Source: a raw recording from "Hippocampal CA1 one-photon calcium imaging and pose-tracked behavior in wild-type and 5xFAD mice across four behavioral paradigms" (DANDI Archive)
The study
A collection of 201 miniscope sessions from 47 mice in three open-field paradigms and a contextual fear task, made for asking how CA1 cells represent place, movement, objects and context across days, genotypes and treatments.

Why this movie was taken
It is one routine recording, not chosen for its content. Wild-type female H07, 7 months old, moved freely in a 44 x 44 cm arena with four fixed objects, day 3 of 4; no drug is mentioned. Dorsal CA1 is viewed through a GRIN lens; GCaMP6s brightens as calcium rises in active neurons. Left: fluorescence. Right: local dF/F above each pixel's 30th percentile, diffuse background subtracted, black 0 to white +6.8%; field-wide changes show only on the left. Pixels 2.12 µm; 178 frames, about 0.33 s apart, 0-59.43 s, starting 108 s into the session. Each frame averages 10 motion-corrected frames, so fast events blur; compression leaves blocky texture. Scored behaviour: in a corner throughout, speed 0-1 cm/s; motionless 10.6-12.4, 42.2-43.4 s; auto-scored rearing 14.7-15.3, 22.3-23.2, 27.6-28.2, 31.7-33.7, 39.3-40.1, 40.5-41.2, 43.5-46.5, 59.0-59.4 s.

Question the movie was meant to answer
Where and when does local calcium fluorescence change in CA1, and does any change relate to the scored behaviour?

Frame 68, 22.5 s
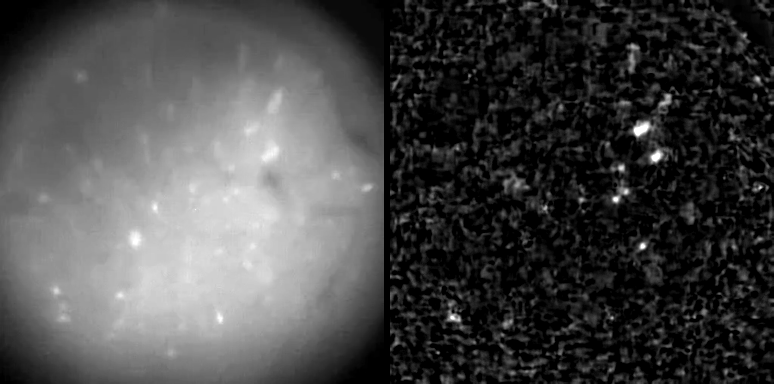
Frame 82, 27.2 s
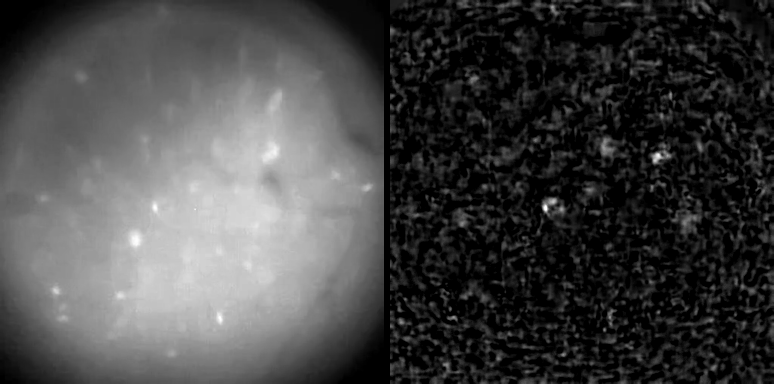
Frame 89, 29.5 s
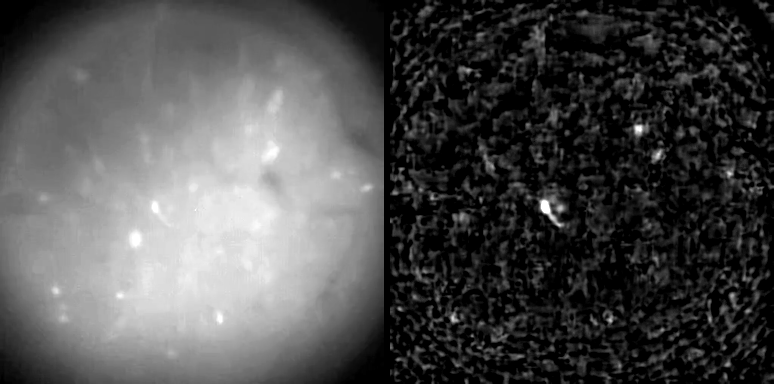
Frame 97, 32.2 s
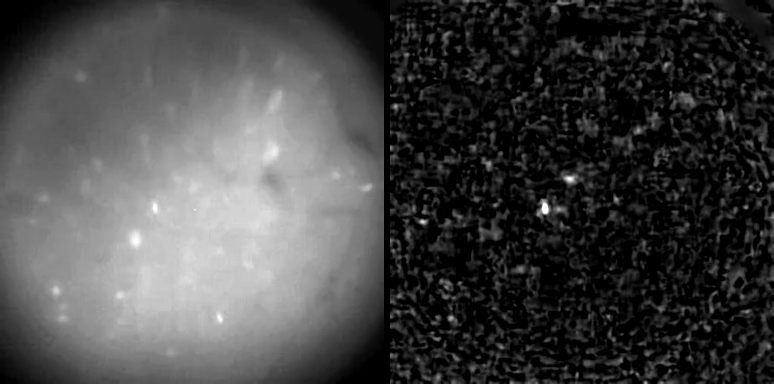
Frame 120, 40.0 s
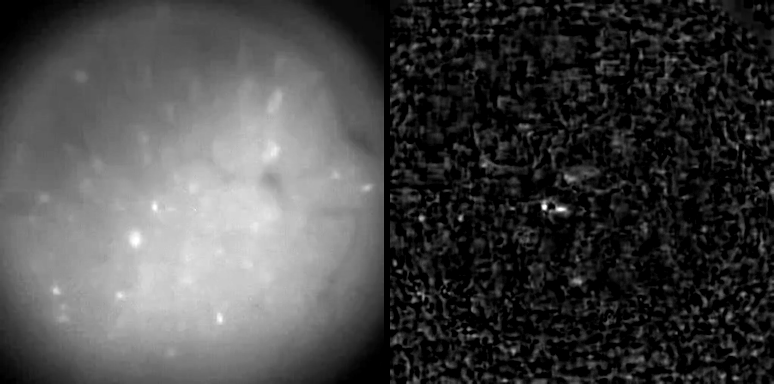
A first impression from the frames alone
Process calcium comes and goes while the soma stays active for about 17 s. The soma is raised in sampled frames from about 24 to 41 s. Its process shows only at about 24.8-25.2 s (faint) and 28.9-30.6 s (strong). It is absent at 33.9, 35.6, 37.3 and 38.9 s, when the soma is still clearly bright. Somatic firing alone therefore does not seem enough to fill the process visibly. Inference: process filling may need high-frequency bursts, coincident synaptic input or release from dendritic inhibition. Faster clearance and low contrast in a thin neurite, or a slight focus change, could also hide weaker filling.

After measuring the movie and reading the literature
Thin branch brightens unevenly as cell body fires
In one hippocampal neuron a fine branch brightens along with its cell body, so its fading when the cell body dims needs no special cause, but in six events the branch was up to about three times brighter for similar cell-body signals, which a compressed, clipped movie cannot explain.

What came out against my reading first. If the process simply mirrored the soma, a line fitted outside the window should predict it inside. It does not: the process is about 5-6 null SD brighter than predicted at 25 s and 29-31 s (4.40 vs 1.42; 5.08 vs 2.22). Across the six somatic events of this movie, process and soma size are not significantly related (rho 0.60, p=0.21), and four events of similar size differ three-fold. Demixing three neighbours did not remove the difference.

What is seen. A thin curved process, very roughly 60 µm long, is attached to a soma left of centre. It stands 7-8 null SD above background in its two main epochs and appears at the same place on days 1 and 2. Lateral motion is at most 0.1 pixel in event frames.

What does not hold in the first reading is equal somatic activity. The soma is clipped in both panels, most at 28.9-30.6 s. From unclipped pixels its level is 12.4 and 19.9 in the two process epochs but 5.7 and then 4.5 in the 'absent' one. At those levels the outside-window relation predicts 0.71 and 0.58; observed are 0.90 and -0.06. So the fading at 34-41 s hardly needs a special cause; it is the brightness of the two earlier episodes that is in excess. Process is detectable in four of six events.

The commitment is therefore limited: graded, probably supralinear following of the soma plus display clipping and neighbour overlap, about 60%; truly variable coupling, about 30%. The other days neither support the dissociation nor exclude it: day 1 has seven events that rank with the soma (rho 0.93) but only one detectable process, and day 2 has three events.

Could the processing have made it? The process, no. The apparent on-off switching, partly yes: clipping hides soma amplitude, the right panel ends at +6.8%, ten frames are averaged so bursts are blurred, compression adds noise, a 30th-percentile baseline comes from a 59 s excerpt, and one-photon light from cells beside the soma mixes in. Clipping should not affect the process pixels, so it cannot make their excess brightness.

Untested are spikes, inhibition, cell type, and whether this is a dendrite or an axon. Claims cover one cell in one mouse.

Nearest published work is PMC6428725: in CA1 oriens/alveus interneurons, somatic events spread into dendrites in some but not all cases during immobility. PMC6974354 shows amplitude-dependent attenuation in cortex. Variable soma-process coupling is thus known; the dataset record does not discuss it.

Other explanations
1. Variable soma-to-process coupling (bursts, coincident input, released inhibition): about 30%. For: four events of similar soma size carry 1.0-3.1 of process; matched-level difference grew, not shrank, after demixing (2.20 vs 0.56). Against: 6 events, one cell; largest 5-frame residual (1.85) is inside the 95% displaced-curve range (2.18), though some of those curves cross active cells; no spikes or inhibition recorded.
2. Neighbours contaminating the soma estimate: real contributor. Rims disagree (75-76: 0.98, 0.56, 0.09). A source just above the soma appears at frames 145-148 and was not placed exactly in the demixing, so event 146 may overstate the soma.
3. Focus or lateral shift: about 5%. Shifts ≤0.1 px in listed frames; sharpness r=0.25, a weak relation that goes in the direction of a focus effect; local axial tilt not excluded.
4. Neurite of another cell: about 5%. Joined to the soma, zero-lag coupling, attached on three days.
5. Noise or compression making the process itself: excluded (7-8 null SD in epochs, recurs on other days).
6. Faster process clearance: little support (R² 0.557 to 0.593).

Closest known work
Nearest: PMC6428725 (opened). Two-photon GCaMP6f of horizontal CA1 oriens/alveus interneurons in awake mice, 9 cells. Same: soma and horizontal dendrites within about 60 µm; dendritic size scales with somatic size in running; in immobility soma-dendrite size correlation is lost and only some somatic events spread (Fig 4C-D captions). Differs: identified interneurons, head-fixed, dendrite resolution. Left as new: only that a similar variability can be seen by one-photon miniscope in one unidentified, freely moving, almost stationary mouse's neuron.
PMC6974354 (opened): V1 layer 5, GCaMP6s; about 40% of somatic events attenuate toward the tuft depending on amplitude and distance. Differs in region, cell type, distance.
PMC12483510 (opened): CA1, somatic imaging only; says it gives no dendritic signal.
PMC13475495, PMC10153397 (abstracts only): CA3 dendrites largely synchronous with the soma, correlation falling with distance; basal dendrites less active.

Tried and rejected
Registered and best-of-25-shift resampling: epoch difference unchanged. Thirds along the process: all dimmer at 101-116, no failure point. Slow-soma, quadratic and threshold models: bright epochs still underpredicted at 75-76. High-threshold soma area: fails at frame 89, where the fixed threshold meets the 255 ceiling. Single-rim soma estimates: inconsistent. Demixing neighbours from unclipped pixels: did not remove the matched-level difference; it counts against my amplitude-only reading. My earlier claim that scaling mostly explains the pattern is narrowed accordingly.

